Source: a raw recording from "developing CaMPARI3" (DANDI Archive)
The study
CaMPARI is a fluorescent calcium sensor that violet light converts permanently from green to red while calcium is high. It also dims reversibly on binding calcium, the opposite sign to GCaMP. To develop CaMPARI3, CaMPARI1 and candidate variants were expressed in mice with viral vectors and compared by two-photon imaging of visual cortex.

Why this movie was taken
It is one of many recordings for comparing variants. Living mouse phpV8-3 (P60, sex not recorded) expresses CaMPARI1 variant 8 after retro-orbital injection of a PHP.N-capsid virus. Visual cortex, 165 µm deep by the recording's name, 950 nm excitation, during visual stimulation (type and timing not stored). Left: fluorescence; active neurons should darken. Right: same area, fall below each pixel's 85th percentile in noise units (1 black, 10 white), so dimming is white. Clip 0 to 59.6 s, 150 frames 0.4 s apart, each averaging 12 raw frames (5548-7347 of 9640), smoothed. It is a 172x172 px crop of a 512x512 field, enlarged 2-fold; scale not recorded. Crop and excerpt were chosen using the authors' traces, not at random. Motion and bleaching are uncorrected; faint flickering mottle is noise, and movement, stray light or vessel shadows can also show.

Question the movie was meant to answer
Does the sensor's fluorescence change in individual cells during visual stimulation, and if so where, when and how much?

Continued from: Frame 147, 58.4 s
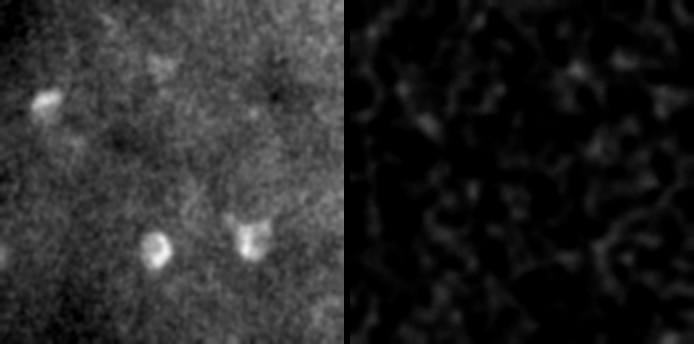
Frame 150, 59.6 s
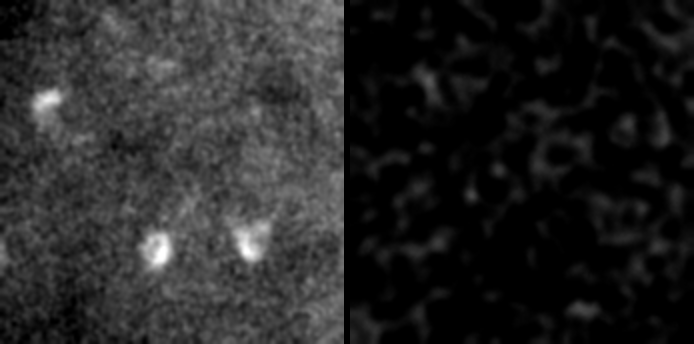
The three neurons end the clip at or above their usual bright, low-calcium levels. The band across the forked neuron breaks up after 58.8 s, leaving a patch beside the soma that is faint by 59.6 s. That cell is displaced sideways most at 59.2 s, so this was probably movement rather than spiking. The farther neuron keeps its cap, and a patch forming by 59.2 s lies in neuropil just beside it. The ring-shaped neuron's rim also brightens. A faint ring of dimming in neuropil at 59.6 s could outline an unlabelled soma, but it matches no labelled cell and noise can make such shapes.

Over the minute, the farther neuron's fall of about 20% at 36.8 s is the strongest single-cell candidate, followed within a second by a weaker, soma-filling dimming of the ring-shaped neuron. Shallower dips of the farther cell near 26.8, 44.8 and 57.6 s each came with movement, so movement could explain the large one too. The steadiest change was the field's 8 s rhythm, probably added light from the stimulus display. Without stimulus times, silence, untuned input and a weakly reporting variant cannot be separated.

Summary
CaMPARI1 variant 8 reports calcium by dimming. Spikes admit calcium, the sensor binds it and its green emission falls, and emission recovers as calcium is cleared and released. Three bright neurons stood out from dimmer neuropil and stayed mostly at their bright, low-calcium levels.

The farther neuron dimmed across its whole soma several times, always unevenly. The deepest fall began near 34.4 s and reached about 20% at 36.8 s (upper half about 28%, lower about 18%); most was recovered by 38.0 s. Shallower dips of roughly 10% came near 26.8, 44.8 and 57.6 s, each with a shift of the cell. The ring-shaped neuron dimmed by about 11% at 37.6 s, rim and centre together, and by about 6% near 52.4 s. The forked neuron dipped by only 5 to 8%.

Dendrite bases and dim centres came and went, probably through small focus shifts. The whole field also brightened for about 4 s in every 8 s, stepping up near 4, 12, 20, 28, 36 and 44 s, more gradually after about 50 s, and down near 8, 16, 23, 32, 40, 48 and 55 s.

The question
The movie answers this only partly. Fluorescence does change in individual cells, most in the farther neuron at 36.4 to 36.8 s, by about 20% of its brightness above nearby neuropil. Soma-sized regions of neuropil never fell even half as far, and a wider area around the cell darkened too, so noise or a sideways slide alone is unlikely. A tilt or sinking of the section remains possible, since outlines changed and a small structure beside the cell dimmed with it. The ring-shaped neuron's weaker dimming at 37.6 s is a second candidate.

Neither can be tied to vision. The farther cell's dips fell in both halves of the 8 s rhythm and did not repeat with it, although a direction-tuned cell would not answer every cycle. One minute holds too few trials, and the weak responses do not show that variant 8 fails.

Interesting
1. The field's rhythm is 8.0 s, with about 4 s bright and 4 s dim. It adds about as much over dark gaps as over bright neuropil, unlike calcium or blood volume, and two other recordings, one from this mouse and one from another mouse with a different variant, keep nearly the same period and phase from the start of recording. Published CaMPARI recordings alternated 4 s of drifting grating with 4 or 8 s of grey screen, and filtered the monitor to limit its light reaching the detector (PMC9871923). This is probably leaked display light marking the stimulus cycle; which half is the grating is unknown. I am confident of the rhythm, fairly confident of the cause. Recording with the laser shuttered and the display running would test it.

2. The ring-shaped neuron's soma-filling dimming followed the farther neuron's deepest fall by about 0.8 s, while the forked neuron stayed level. Shared input or a tilting section could both do this. My confidence in activity is low. Averaging all repeats of each stimulus, with a calcium-insensitive second channel for movement, would separate them.

3. The ring-shaped neuron's centre fell by 11 to 18% at 18.8 to 19.2 s while its rim hardly changed, suggesting a nucleus with little sensor passing through the section. At 37.6 s rim and centre fell together. Comparing the two may help tell section shifts from calcium. I am moderately sure; a z-stack with a nuclear stain would test it.

